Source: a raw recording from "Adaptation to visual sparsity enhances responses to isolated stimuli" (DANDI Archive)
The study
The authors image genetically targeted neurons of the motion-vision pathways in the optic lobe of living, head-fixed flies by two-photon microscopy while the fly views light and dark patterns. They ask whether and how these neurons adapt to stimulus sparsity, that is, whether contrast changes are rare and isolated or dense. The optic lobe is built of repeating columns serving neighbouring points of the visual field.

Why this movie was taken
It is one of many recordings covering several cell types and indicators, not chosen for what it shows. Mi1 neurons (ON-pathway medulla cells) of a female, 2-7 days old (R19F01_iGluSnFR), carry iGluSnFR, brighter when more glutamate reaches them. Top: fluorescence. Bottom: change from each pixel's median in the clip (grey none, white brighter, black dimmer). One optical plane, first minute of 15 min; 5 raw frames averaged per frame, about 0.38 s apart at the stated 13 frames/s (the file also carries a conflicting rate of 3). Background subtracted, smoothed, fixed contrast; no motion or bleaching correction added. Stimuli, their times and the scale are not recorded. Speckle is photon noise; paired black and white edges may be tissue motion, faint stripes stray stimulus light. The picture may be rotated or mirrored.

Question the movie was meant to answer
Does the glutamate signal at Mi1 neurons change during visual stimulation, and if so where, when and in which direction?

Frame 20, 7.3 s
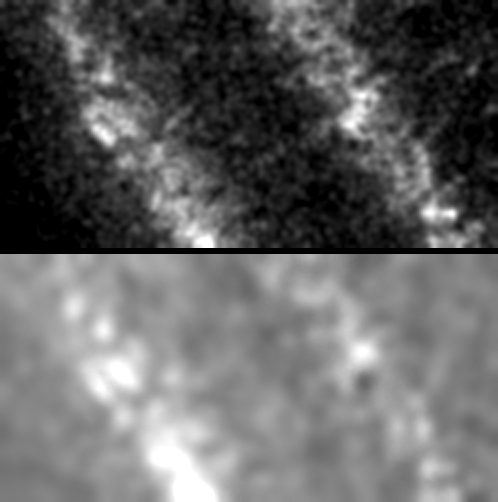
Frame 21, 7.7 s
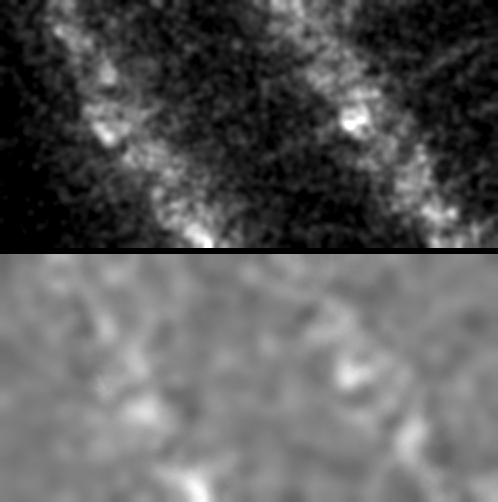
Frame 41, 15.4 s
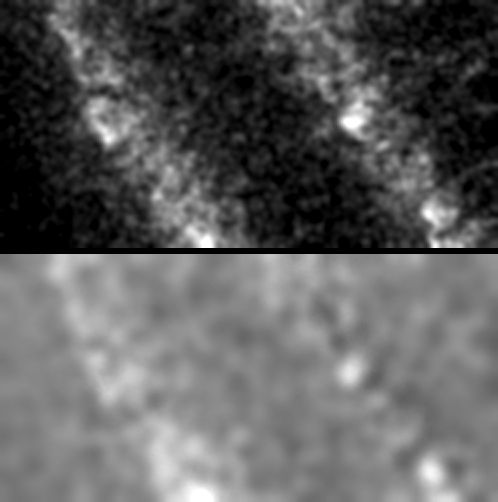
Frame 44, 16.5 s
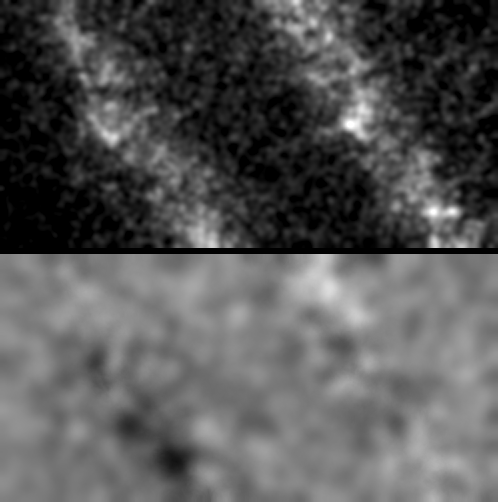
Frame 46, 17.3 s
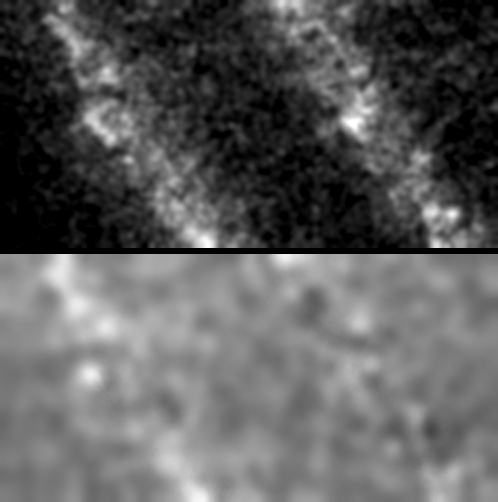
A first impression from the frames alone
The cycles may be fast waves down the layer rather than flashes in unison. Seen: the upper end is already bright while the rest of the layer is at or below its median at 6.5, 15.0 and 16.9 s, each one or two frames before the whole layer brightens (7.3, 15.4, 17.3 s). The lower end holds a remnant after the rest has faded at 7.7 and 8.5 s, and is the brightest part at 10.0 s. Inference: the summary treats this period as light and dark filling the visual field, but a steady upper-to-lower lag would suit a drifting pattern or quickly moving edge. A latency gradient between columns would also fit. The lag is close to one averaged frame, so it is poorly resolved here.

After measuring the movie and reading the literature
Upper end of layer brightens early; cause unsettled
During a two-second visual cycle the glutamate signal at one end of the layer does brighten early, but whether this is a very fast sweep along the layer or a locally different response shape cannot be decided at this frame rate, and uneven stray light inflates the delay.

Between 4 and 18 s, brightness in the first layer of this Mi1 glutamate recording alternates about every 2.05 s. The first reader saw the upper end brighten a frame or two early. At 6.5, 15.0 and 16.9 s this is in the pixels: the upper three of eight segments are raised while the others are near or below baseline. The lower remnant is clear at 10.0 s and weak at 7.7 and 8.5 s.

What cannot be settled should come first. The stimulus log and the unaveraged frames are not available, and the model test I added came out partly against me. When cycles are held out, a simple delay predicts the lower end of the main movie slightly better (error 0.34) than a free waveform (0.38). A travelling pattern is therefore not excluded.

The fitted lag is 0.32 s, well beyond an equal-phase null, and motion correction does not change it. Its sign repeats in four of four other Mi1 flies. But dim tissue between the layers also cycles, differently in upper and lower rows. Subtracting it leaves 0.24 s here and 0.05-0.13 s elsewhere, above zero in two of those four flies. A top-to-bottom scan could add about 0.05 s. In the main movie the lower end peaks only 0.05 s and rises 0.08 s after the upper, whereas a simulated 0.3 s delay would give a peak lag of 0.25-0.34 s.

The alternative is a local difference in response shape. A free shape predicts best in three of five flies, a delay in one and no delay in one. My earlier argument, that the lower end fades about 0.5 s later in the pooled flies, weakened on checking: after stray-light subtraction fall lag exceeds rise lag reliably in one of five flies, and fall times are noisy. A brief upper rebound early in the dark phase survives correction in the main fly, in five of five sampled frames, but is not clear in the other four.

Travelling signals are visible to the same measurement later: downward in eight of eight events and upward in seven of eight, in four flies; the fifth fits in two of four. Opposite directions largely cancel, which leaves little for a fixed latency between columns.

The nearest paper I opened, PMC6845231, reports Mi1 iGluSnFR signals to full-field flashes, with weak increases to both ON and OFF in M9/10; that is one possible source of the rebound. Off-screen receptive fields, proposed for Tm9 (PMC8371135), are another. Neither was tested here. I put about 50% on near-simultaneous drive with local shape differences, 20% on a fast sweep and 20% on stray light and scanning.

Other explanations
1. Fast edge or drifting pattern along the layer: about 20%. For: delay model best in main; lag sign same in 5 of 5 flies raw. Against: peak and rise lags only 0.05-0.08 s in main; step in main; lag 0.05-0.13 s in the other flies after subtraction. A sweep under about 0.1 s is not resolvable.
2. Stray light and row-by-row scanning (up to about 0.05 s by inference; direction unknown) as the whole cause: about 20% for main, likely for most of the lag in the others. For: subtraction lowers the lag in 5 of 5 flies. Against: main keeps 0.24 s and the rebound. Subtraction may also remove real out-of-focus signal.
3. Fixed column-latency gradient: about 8%. Later travelling events, after subtraction, go downward at 28 and 56 s in 8 of 8 events, upward at 39 and 48 s in 7 of 8, in four flies; the exception is other2 at 39 s (+0.35 s). Other6 fits in 2 of 4, so 17 of 20 overall; it was set aside because its events were unclear. Averaging opposite directions leaves about +0.05 s, or +0.10 s with the exception included (inference). Assumes equal edge speeds.
4. Displacement: about 2%. Shifts at most about 2 enlarged pixels; registration changes nothing. Out-of-plane motion is untested.

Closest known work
Nearest: PMC6845231 (opened in passages): iGluSnFR on Mi1 during 5 s full-field flashes; M1 and M5 brighten at OFF and dim at ON; M9/10 gives weak increases to both. Same cell and sensor, and a dual-polarity signal that could resemble the upper rebound. Differs: layer averages; the passages read give no map or phase along a layer. What is left as new is only the position dependence within a layer, in few flies.
PMC13211874 (opened in passages): Mi1 calcium to full-field flashes is transient then plateau; silencing C2 enhances the peak, which then decays slowly. Differs: calcium, not glutamate; silencing, not position.
PMC8371135 (opened in passages): a few Tm9 cells respond inversely to full-field OFF, probably because receptive fields lie off the screen. Same idea: position relative to the screen changes flash responses. Differs: Tm9 calcium.
PMC8967382 (opened in passages): lamina neurons L1-L3 to full-field flashes; nothing on phase along a layer in the passages I read.

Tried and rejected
Motion regression and registration (rebound rechecked). Permuted-residual null, odd/even cycles, halves. Whole-waveform cross-correlation: lag 0.06-0.13 s in all five. Crossing times, pooled raw, then per fly, subtracted and bootstrapped, with simulated delays: the earlier fall-time argument weakened. H1 versus H2. Held-out-cycle models: favour delay in main. Dim-tissue subtraction. Right-hand layer: weak first harmonic, lags near half a cycle in two flies, not used. 
Raw-data handling: averaging 5 frames blurs to 0.38 s and cannot by itself create a consistent lag between rows, but it hides any sweep below about 0.1 s; sub-frame phase comes only from folding about 5.3 frames per cycle. The global background subtraction leaves row-dependent residue that can create part of the lag. One plane and the first minute only. Frames near saturation were not tested separately. Layer identity, signal sign and scan direction unsettled. Search quota was exhausted.

